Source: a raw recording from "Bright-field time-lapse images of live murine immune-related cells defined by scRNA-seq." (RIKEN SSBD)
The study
The depositors filmed single live mouse cells in bright field, then isolated each with an automated cell picker and profiled it by single-cell RNA sequencing, which gave its type. One set covers three cell lines (T cell, leukemia, hematopoietic progenitor); the other covers primary blood CD4+ T, CD8+ T and B cells.

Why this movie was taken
It is one of many recordings pairing a cell's appearance over time with its sequenced type; it was not chosen for any event. This cell was assigned to the hematopoietic progenitor line; the three lines were imaged as a mixture (inferred from the file name). No treatment or stimulus is recorded; medium, temperature and substrate are unknown. Nikon Ti2-E, 20x objective, one focal plane, no fluorescent marker: grey levels are optical contrast and depend on focus. 30 frames, 1 min apart, 0 to 29 min. The 32 x 32 µm crop (0.08 µm per pixel after 4x enlargement; original 0.32 µm) appears re-centred on the cell each frame (inferred), so travel cannot be read and surrounding objects may shift with the crop. Other cells in view are of unknown type.

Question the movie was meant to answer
What do the outline, size and internal texture of this cell look like over 29 min, and do they change?

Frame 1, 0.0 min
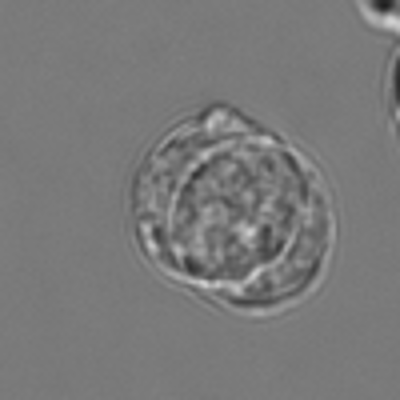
This recording follows a hematopoietic progenitor-line cell, a suspension-type blood precursor. Cells like this normally keep a large nucleus of fairly open chromatin in a modest rim of cytoplasm, which holds the mitochondria and vesicles. Beneath the membrane, an actin-myosin cortex sets the outline: its tension rounds the cell, and local weakening or actin assembly lets the surface bulge or extend. The recording gives no stimulus, so it follows the cell's unprompted behaviour over 29 min: whether the cortex remodels, the nucleus shifts or the volume changes, in a cell whose type was later read from its RNA.

At the start the object is probably not one rounded cell with its nucleus on view. Two smooth outlines, each about 13 µm across and offset by about 3 µm, cross to make a shape about 16 µm wide, leaving granular crescents on opposite sides and a notch where they meet. A nuclear envelope would stay inside the plasma membrane, but these inner lines run on into the outer contour, so they are probably plasma membrane. Two overlapping cells would give this, as would one compact cell body resting off-centre on its own flattened margin; one frame cannot separate them. No condensed chromosome plate is evident, which fits interphase. A small cap-like protrusion stands on the cortex of one outline, either a bleb or a small actin-driven protrusion.

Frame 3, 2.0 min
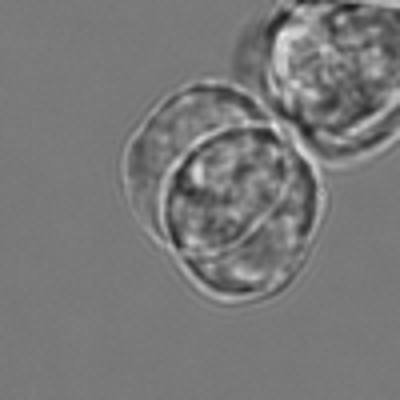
Two cells, one lying partly over the other, remain the simplest reading of this object. Two smooth outlines, each roughly 12 to 14 µm across, cross each other, with shallow notches in the silhouette where they meet. The lens they share has dense texture, as expected where light passes through two layers. The main alternative is one compact cell seated on a flattened margin of its own, whose edge would show through the body; a single folded cell is less likely. If there are two cells, which of them was sequenced is unclear.

The outlines have shifted against each other, from about 3 to about 4 µm apart, so the shared region has narrowed. The cap seen at the start is gone by 1 min, and the ragged edge there is smooth by 2 min, so the actin cortex probably retracted the protrusion and rounded the surface. A third cell of unknown type has closed the gap and now abuts or overlaps the pair; crawling or fluid drift could have brought it there.

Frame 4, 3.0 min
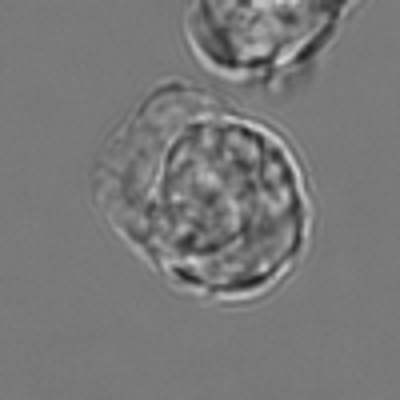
The partly hidden partner has lost its smooth outline: its outer edge, a clean arc a minute ago, is now faint and ragged. It reaches a little under 5 µm beyond the compact cell instead of about 4 µm, so it has advanced less than 1 µm, and the main change is in the character of the edge. Actin-driven ruffling could roughen a margin in this way. A change of height would also weaken it: the edge is now darker than its surroundings where it was bright a minute ago, while the compact cell's rim stays bright, as if the margin had moved relative to the focal plane. Sliding between the layers could contribute. The compact partner stays rounded under an apparently tense cortex, its interior still coarsely mottled.

An inner arc still crosses the compact cell, consistent with overlap, but it would also fit the far edge of a thin sheet lying under or over one cell, so my two-cell reading is not secure.

The third cell has shifted around the pair and a clear gap has reopened, so any contact was brief and not firmly adhesive. It carries a small protrusion on the side facing the pair, possibly a retracting process or a bleb.

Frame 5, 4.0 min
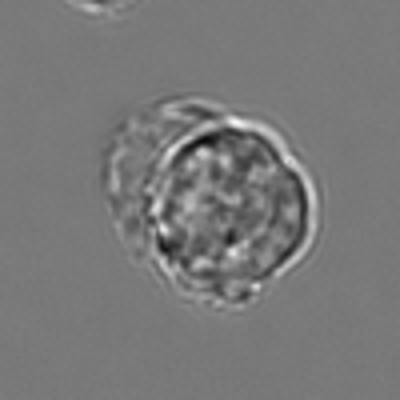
The faint margin has drawn back and is ruffling, reaching about 4 µm beyond the compact body instead of about 5 µm. Its edge is now rippled, with a fold-like ridge where it meets the body nearest the third cell's earlier position. Actin sheets in other leukocytes often extend and fold back within minutes, so this is probably active cortical remodelling, though sliding or a focus change could contribute.

The inner arc that suggested overlap has mostly faded, leaving only a weak curve inside a continuously bounded, mottled body. This weakens my two-cell reading: a single cell with a thin lamella beside its thick, nucleus-containing body now fits at least as well. The remaining curve might be the nuclear border, but focus could also hide a second cell.

The body's cortex has a new shallow notch, and a small, irregular protrusion has appeared at its lower edge, either a bleb or a ruffle. The third cell is farther away, so this activity continues without visible contact with it.

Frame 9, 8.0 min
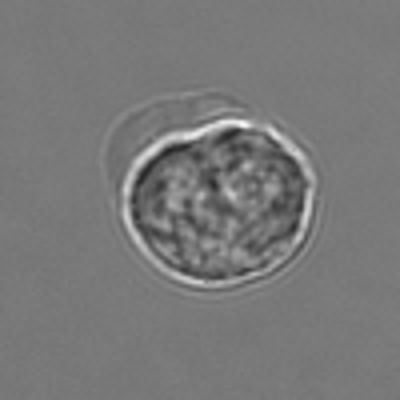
The pale margin beside the body disappeared for a minute and then returned in the same place, so it is probably one persistent structure that was briefly hidden, not a fresh protrusion. At 5 min a single rounded body with a small ragged patch is all that shows. By 6 min a pale, smooth-edged extension again reaches 3 to 4 µm beyond the body, on the same side and about as far as at 4 min, and it persists at 8 min, now reaching about 3 µm. The body's rim is equally strong at 5 and 6 min, so a general focus change does not explain the gap; the structure may have slid under or over the body, or been pulled in and re-extended.

At 6 min an arc inside the body completes the extension's outline into a circle about 13 to 14 µm across. A second cell of ordinary size, or a flat disc-like margin with the body seated on it, would look like this; a bleb would not be expected to. Blebs in other cells also expand within about 30 s and retract over 1 to 2 min [PMC4632591], while this lasts at least 2 min. The extension has weak texture, far less than the granular body, which fits a thin sheet or a pale, possibly damaged or defocused, cell. Its edge changes from dark to bright between 7 and 8 min while the body's rim does not, so it probably lies at a different height and is shifting.

By 8 min the body is wider than tall (about 15 by 13 µm) and dented beside the extension, perhaps by local cortical contraction. No clear volume change is evident, and the third cell is out of view.

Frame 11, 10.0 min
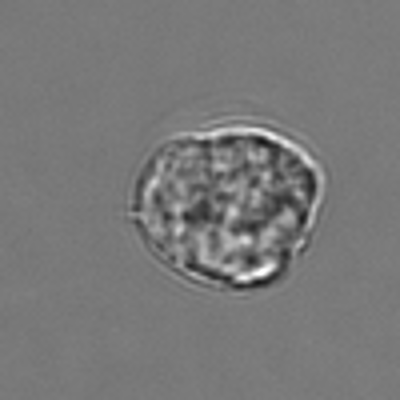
The pale extension is disappearing while the cell's cortex reorganises elsewhere. Its reach beyond the body falls from about 3 µm at 8 min to about 2.5 µm at 9 min and 2 µm at 10 min, but its edge fades faster, to roughly a quarter of its strength within a minute and to a bare trace by 10 min. A thin sheet being drawn back and thinning would do this; so would a second cell sliding under the body while leaving the focal plane. Lamellipodia in other cells last from about 30 s to many minutes [PMC3914813], so a sheet visible from 6 to 9 min is plausible; an ordinary bleb, which retracts within 1 to 2 min [PMC4632591], fits less well.

The body's smooth oval becomes angular at 9 min, and by 10 min the side opposite the extension has a notch beside a thick, fold-like rim, while a tiny spike projects near the extension's former base. Uneven myosin tension and local actin assembly could produce these, with the spike perhaps a retraction fibre or filopodium.

The interior has become coarser: granule contrast has risen by about a third since 8 min. This may be organelle rearrangement, loss of an overlying or underlying layer, or a focus change, since the rim weakens as the granules strengthen. The body measures about 15 by 12.5 µm, so it shows no clear swelling or shrinkage.

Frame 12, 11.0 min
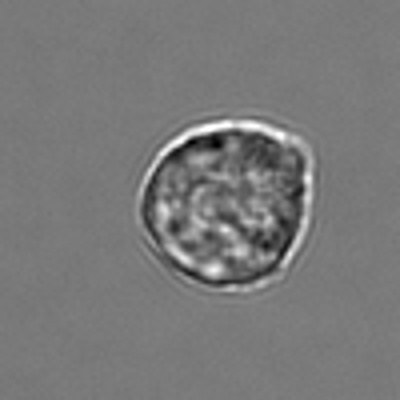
The cell has rounded up within a minute, which suggests that cortical tension has evened out around its surface. The notch and thick fold opposite the old extension have smoothed out, the tiny spike is no longer visible, and no trace of the pale extension remains. Myosin contraction of a continuous actin cortex, with the protrusions drawn back in, would do this; the cell could also have rolled, turning its folds out of view. Rounding is incomplete: one blunt corner remains, perhaps a small bleb or a patch of cortex still under uneven tension.

The body now measures about 14 by 13.5 µm, with nearly the same projected area as before, so this is a shape change without clear swelling or shrinkage. A single closed outline, with no second edge crossing it, shows one cell from here on in this focal plane, but it does not settle what the extension was: a retracted sheet and a neighbour that left or went out of focus would both end this way. The granules keep the stronger contrast they gained by 10 min, in a different pattern, with a faint curved line near the centre that might be a nuclear fold or aligned organelles, but rolling or focus could also produce it.

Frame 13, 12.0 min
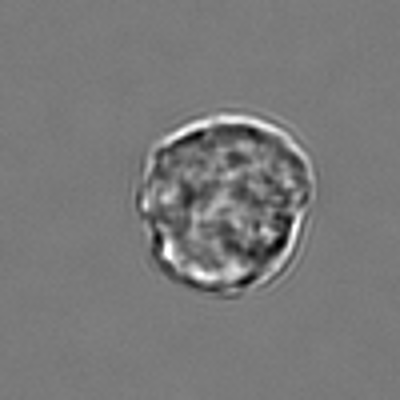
The cell has not settled into a relaxed sphere: its cortex is being remodelled again, now on both flanks. The blunt corner seen at 11 min has blended into a smooth arc, while shallow notches have appeared on nearly opposite sides, one beside a small bump. The body does not pinch between them: its width, about 13 to 13.5 µm at the notches, tapers steadily toward the lower edge as a rounded cell's would, so these are separate local dents, not a contracted band. Small patches of myosin contraction could make them, or ruffles and small blebs could rise beside them. Paired notches would also fit an overlapping second cell, but no second outline crosses the interior. With no true waist and no visible separated chromosomes, nothing suggests division.

The overall size remains about 14 by 14.5 µm, so there is no clear volume change. The faint central curve is no longer recognisable and the granules are rearranged, which weakens the nuclear-fold idea and fits organelle movement, rolling or a focus change.

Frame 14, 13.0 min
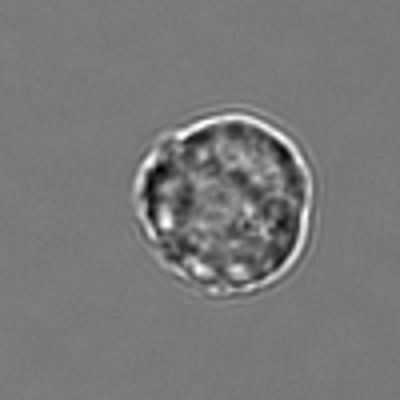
The cell has smoothed both flanks within a minute, so the dents were transient and the cortex has probably evened out its tension again. Both flank notches have filled out, with only a slight flattening left on one side. Short-lived patches of myosin contraction that relaxed would fit, as would ruffles or small blebs drawn back in beside them; rolling could also have turned the notches out of view.

Remodelling continues at smaller scale: a shallow new notch interrupts the rim on the upper flank, and the lower edge is faint and uneven, perhaps from small ruffles or blebs.

The body is still about 14 by 14.5 µm, with no clear volume change. The bright crescent beneath the lower membrane has given way to separate bright spots, which could be vesicles or lipid droplets, although a focus shift or rolling could also break up a membrane fold's contrast this way. The nuclear border remains unresolved.

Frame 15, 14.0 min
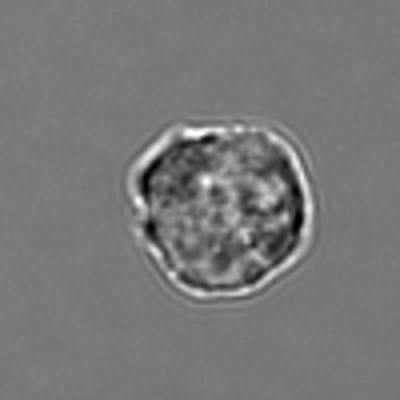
The cell has lost its even rounding again: its cortex is now drawn into an angular outline, with flattened stretches meeting at blunt corners. Uneven cortical tension could do this, with more contractile patches flattening beside softer ones that bulge, although a slight roll could also bring a different profile into view. The upper-flank notch has filled out into a straight, thick-rimmed shoulder, while a small new notch with a bead-like bump interrupts the membrane lower on that flank. The faint, uneven lower edge is now sharp and continuous, so any small ruffles or blebs there were probably drawn in. These sites of remodelling last only about a minute, with no single persistent front.

The bright spots beneath the lower membrane are gone, and one spot now lies nearer the centre. This weakens the idea of droplets fixed there; organelle movement, rolling or focus could explain it. At about 14.5 by 14 µm, the cell shows no clear volume change.

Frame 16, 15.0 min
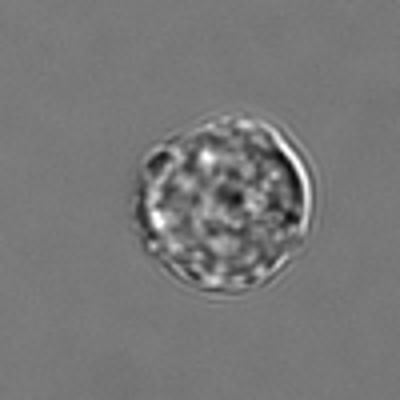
The cell has drawn in its angular shoulder and become rounder, while a new, small compartment has formed at that site. The straight stretches and blunt corners have largely smoothed out, so cortical tension has probably evened out again, though not everywhere. Where the thick-rimmed shoulder stood, a rounded pocket about 2 to 3 µm across, smooth inside and free of visible granules, is set off from the granular body by a thin inner border. This would fit a small bleb holding cytosol but few organelles, or a ruffle folding back over the surface; a peripheral vacuole is also possible. On the opposite lower flank, the rim is interrupted at a shallow indentation.

Much of the membrane has lost its strong edge contrast and the interior looks coarser, which suggests a focus change or rolling rather than certain organelle rearrangement. The cell measures about 14 by 14 µm; the slight decrease is too focus-dependent to show volume loss.

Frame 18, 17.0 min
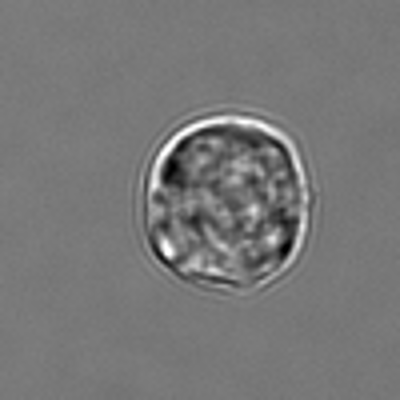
The cell has smoothed most of its surface, passing through a brief stage in which a broad granule-poor zone lay beneath one flank. At 16 min the small pocket is no longer distinct; near its site, a crescent without visible granules curves between the membrane and the granular body, with a sharp inner edge. Cytosol spreading beneath a wide, shallow bleb could do this, as could the pocket flattening back into the body or a fold. Part of the dark band is probably a focus effect, since a similar one lines the opposite rim.

By 17 min only a small patch remains, and the ragged rim below it has become smooth, so protrusions there were probably drawn in. The persistent-vacuole idea is now less likely. The cortex is not fully relaxed: at the lower edge two arcs meet at a shallow notch beside a fold-like line, perhaps a new crease. The body is about 13 by 14 µm, slightly narrower, but this is within what focus or rolling could cause. The granules have again changed pattern, and no nuclear border is resolved.

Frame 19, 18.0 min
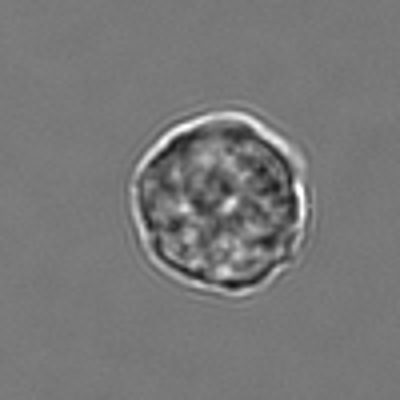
The cell has left its nearly smooth state within a minute, and its cortex is again working in patches. The upper flanks, an even arc at 17 min, have flattened into shallow facets meeting at a blunt crown, as they would if contractile stretches of cortex alternated with softer ones. One flank now carries two small irregularities: a faint bulge where the rim loses contrast, and lower down a notch beside a slim pocket outside the granular body. Both could be small blebs or ruffles; a roll could also have brought existing folds into profile.

The crease at the lower edge has opened into a continuous rim, so it was short-lived and was not a deepening furrow. The dark granule-poor patch is also gone, consistent with the shallow bleb or fold having flattened back.

The body again measures about 14 by 14.5 µm, so the slight narrowing at 17 min was probably shape, orientation or focus rather than lasting volume loss. The granules are rearranged, and no nuclear border is resolved.

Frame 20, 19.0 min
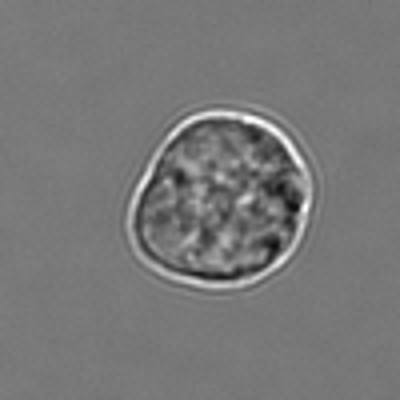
The cell has drawn its surface irregularities back in and replaced its facets with a smooth, rounded-triangular outline, so cortical tension is now varying over broad stretches rather than in small patches. The blunt crown has widened into an even arc, and the notch and slim pocket on the lower flank have merged into a continuous rim. This fits small blebs or ruffles being reabsorbed within about a minute, although a roll could also hide them.

The opposite flank has become straight to slightly concave, above a broad lower bulge. Its interior looks finer and less granular than the rest, perhaps because cytosol has shifted into a softer region, or because the nucleus lies there; no border is resolved. Dense patches now lie beneath the flank that lost its pocket, possibly organelles or folded membrane, though focus contributes. A bright elongated spot near the centre may be the same organelle as before.

At about 14.5 by 14 µm, the cell shows no clear volume change.

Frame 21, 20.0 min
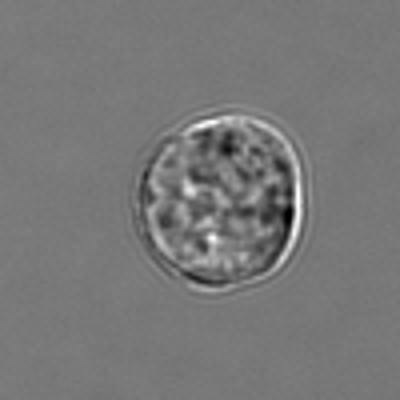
The cell has pulled in its broad lower bulge, and the straight-to-concave flank above it has become convex, leaving a rounder body. Tension probably evened out over that side as cortical myosin drew the bulge back, although a roll could also replace one profile with another.

That flank is now bounded differently: a thin, granule-free margin, under 1 µm wide, follows the granular body from a small step near the crown to the lower edge. A shallow bleb or a thin actin-driven ruffle would fit, but the rim's contrast is reversed there, so a tilt or focus difference could produce much of the band. A slight notch also marks the lower edge on the opposite side.

The fine-textured region by that flank is now coarsely mottled, which weakens my suggestion that it marked the nucleus. The cell measures about 13 by 14 µm, as at 17 min; that narrowing reversed within a minute, so this one is not yet evidence of volume loss.

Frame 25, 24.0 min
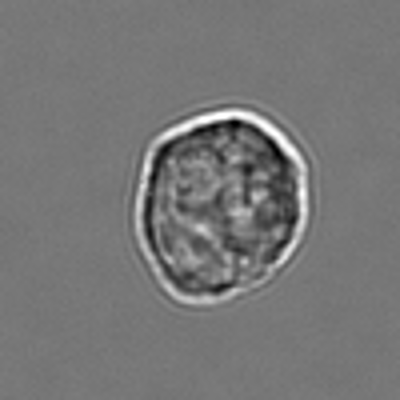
The cell has moved from smooth rounding to its most angular shape for several minutes, so its cortex is still pulling unevenly. It took in the thin margin by 21 min while becoming a tall oval, then rounded by 22 min with one flattened shoulder and a faint thin margin again along the same flank. At 23 min a single blunt corner stood out on the opposite flank between two straighter stretches, and by 24 min facets and corners ring most of the body. Stiff, contractile patches alternating with softer ones would produce this, although a roll could contribute. The lower edge keeps a thin, slightly notched rim, perhaps a small ruffle or crease.

The cell now measures about 13.5 by 15.5 µm, with a projected area some 10 to 20% larger than at 20 to 23 min. The rim is also thicker and brighter than at 20 min, as a focus shift would make it, so swelling is not established. The narrowing at 20 min did not become a sustained shrinkage.

A curved line inside one flank at 22 min and a diagonal streak at 24 min could be nuclear folds, surface creases or aligned organelles; neither persists long enough to tell.

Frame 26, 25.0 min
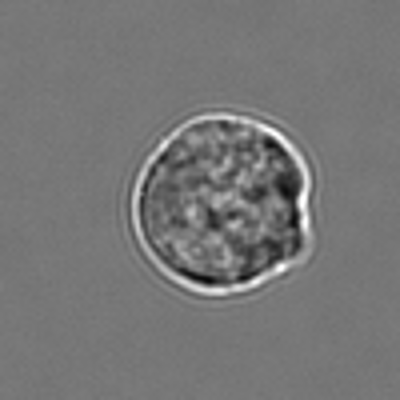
The cell has rounded up over most of its surface within a minute and concentrated its irregularity on one flank. The facets and corners at 24 min have merged into a nearly circular arc, so cortical tension has probably evened out there. The remaining flank, convex a minute ago, is now indented, and just below the dent a blunt lip projects about 1 µm, its tip bounded by a fainter rim. Local myosin contraction pulling the dent inward, with cytosol pushed into a softer neighbouring patch, would explain the pair. An actin-driven ruffle or a fold rolled into profile is also possible.

Dense patches lie beneath the dent, perhaps crowded organelles or infolded membrane, although focus adds to their contrast. The diagonal streak is gone, which weakens the idea of a stable nuclear fold.

The cell is about 14 by 14.5 µm, yet its projected area has fallen by only 2 to 3% since 24 min. The last minute was therefore mainly a change of shape, from tall to round, and the outline is still larger than at 20 to 23 min. Its rim is as bright as at 24 min, so focus could account for that difference and swelling remains unproven.

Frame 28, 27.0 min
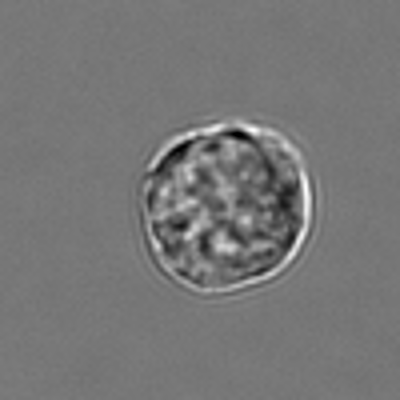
The cell has drawn in its lip and filled the dent, then shifted its surface activity to new sites. By 26 min the indented flank is a smooth convex arc, while a small pointed tip with a faint rim stands at the lower edge and a blunt corner marks the opposite flank. The tip could be the old lip carried round by a roll or a new small bleb or ruffle. It is gone by 27 min, so it lasted no more than about two minutes.

At 27 min a curved dark line sets off a lens-shaped zone, about 2 µm wide, between the crown and the formerly dented flank. The zone holds some fine texture, so it fits a fold, or a bleb that organelles have begun to enter, better than a purely cytosolic bleb; a nuclear border is less likely but possible. A small step also breaks the rim on the opposite flank.

The cell measures about 13 by 14 µm, but its thinner rim and coarser interior suggest a focus change, so volume loss is not established.

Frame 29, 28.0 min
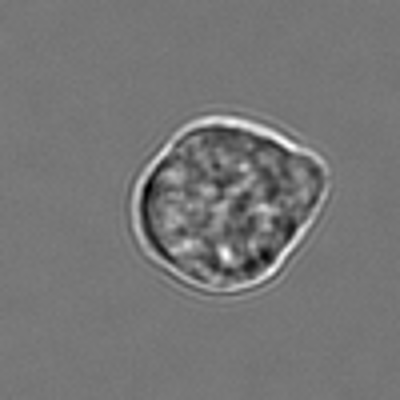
The cell has pushed a broad, blunt protrusion out of one flank within a minute. The lobe projects about 2 µm from a base roughly 4 to 5 µm wide, close to where the lens-shaped zone lay at 27 min. The dark line that bounded that zone is gone, and mottled texture continues into the lobe without a border. This fits a bleb or fold that has opened into the main cytoplasm, with contractile cortex elsewhere driving cytosol and organelles into a softer patch. An actin-driven pseudopod is also possible, and a roll could have turned the fold into profile.

The surface beside the lobe is shallowly notched on the crown side and straightened on the other, as uneven tension would produce, while the step on the opposite flank has smoothed out. Dense patches lie beneath the straightened flank, perhaps crowded organelles.

The cell now measures about 15.5 by 14 µm. The lobe explains much of the extra width, and the thicker rim suggests a focus shift, so swelling is not established.

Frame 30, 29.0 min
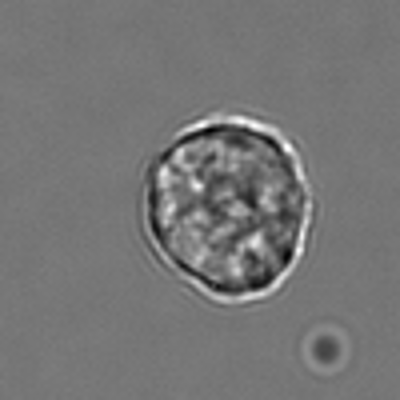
The cell has drawn in its broad lobe within a minute, leaving a smooth, convex flank with only a slight step in the rim. Actin and myosin rebuilding beneath a bleb would pull it back at this pace; a retracting pseudopod or a roll remains possible. A small, out-of-focus particle is now nearby, but no detachment is visible and the lobe had no narrowing neck, so shedding is unlikely.

The body is now taller than wide, about 13 by 15 µm, and its lower flank opposite the lobe's site is flattened to slightly concave, so cortical tension is still uneven. Dense patches remain beneath the membrane below the lobe's former base, while the other granules are rearranged. The weak rim on one upper flank may reflect tilt or focus.

Over 29 min the cell stayed intact and repeatedly reshaped its surface, with no division or lasting polarity, and once it stood alone its size showed no trend. One change lasted: the granules gained contrast around 9 to 10 min, as the pale extension faded, and have kept it. Organelle rearrangement, a lost overlapping layer or a change of focus could each explain this. The early extension remains unexplained, and the nucleus was never clearly resolved.

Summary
A blood progenitor's outline depends on its actin-myosin cortex: even tension rounds the cell, while soft or actin-assembling patches let the surface bulge or ruffle. From 0 to 2 min two outlines, each about 13 µm across, crossed; the fainter one became ragged at 3 to 4 min, was absent at 5 min, returned on the same side at 6 min and faded to a trace by 10 min. It was probably one persistent object, either a second cell or a thin sheet with the compact body seated on it. From 11 min a single closed outline alternated between rounding (11, 17, 25 min) and irregular shapes: paired notches at 12 min, a granule-poor pocket at 15 min, facets at 24 min and a lobe about 2 µm long at 28 min, gone at 29 min. Most features lasted only one or two minutes. Shifting cortical tension with small blebs or ruffles probably explains this, though rolling could mimic some changes. The cell stayed intact, did not divide and kept no front.

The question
Partly. From 11 min the outline clearly changes, moving between near-round and angular or lobed shapes (compare 23, 24 and 28 min). The cell stays about 13 to 15.5 µm across; its projected area varies by about 5% around its mean with no trend, partly with focus, and one focal plane cannot give volume. The object was about 16 µm wide at 0 min; its later compactness could mean a retracted sheet or a departed neighbour, so I cannot call it shrinkage. The interior is mottled throughout, with its pattern changing every minute; its contrast rose by about a third between 8 and 10 min and stayed high. Organelle movement, loss of an overlapping layer, rolling and focus are not separable. The nucleus is never resolved. Whether the early frames show one cell remains open.

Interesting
1. The cortex remodels repeatedly without a recorded stimulus or lasting polarity. Three other recorded cells of this line also change shape from minute to minute without a lasting size change, so this is probably the line's usual behaviour under these conditions. It could be spontaneous contractility, or a response to handling or imaging. I am fairly sure of the shape changes, not their cause. Test: image labelled actin and myosin with blebbistatin or an Arp2/3 inhibitor, and vary light dose.

2. The crossing outlines at 0 to 2 min and the extension at 6 to 10 min share a side, a size and a similar reach, so they are probably the same object. A full cell-sized outline favours a second cell. However, another cell of this line, with no neighbour in view, carries a thin second outline, about 1 to 2 µm wide, that comes and goes, so a sheet remains possible. Confidence is low, but it matters for which cell was sequenced. Test: membrane-dye z-stacks, the uncropped recording, and a check of the transcriptome for mixed identity.

3. The pocket at 15 min and crescent at 16 min lacked granules, whereas the 28 min lobe contained them. They may be blebs at different stages of organelle entry; confidence is low to moderate. Test: membrane, cortex and organelle labels at seconds-scale intervals.

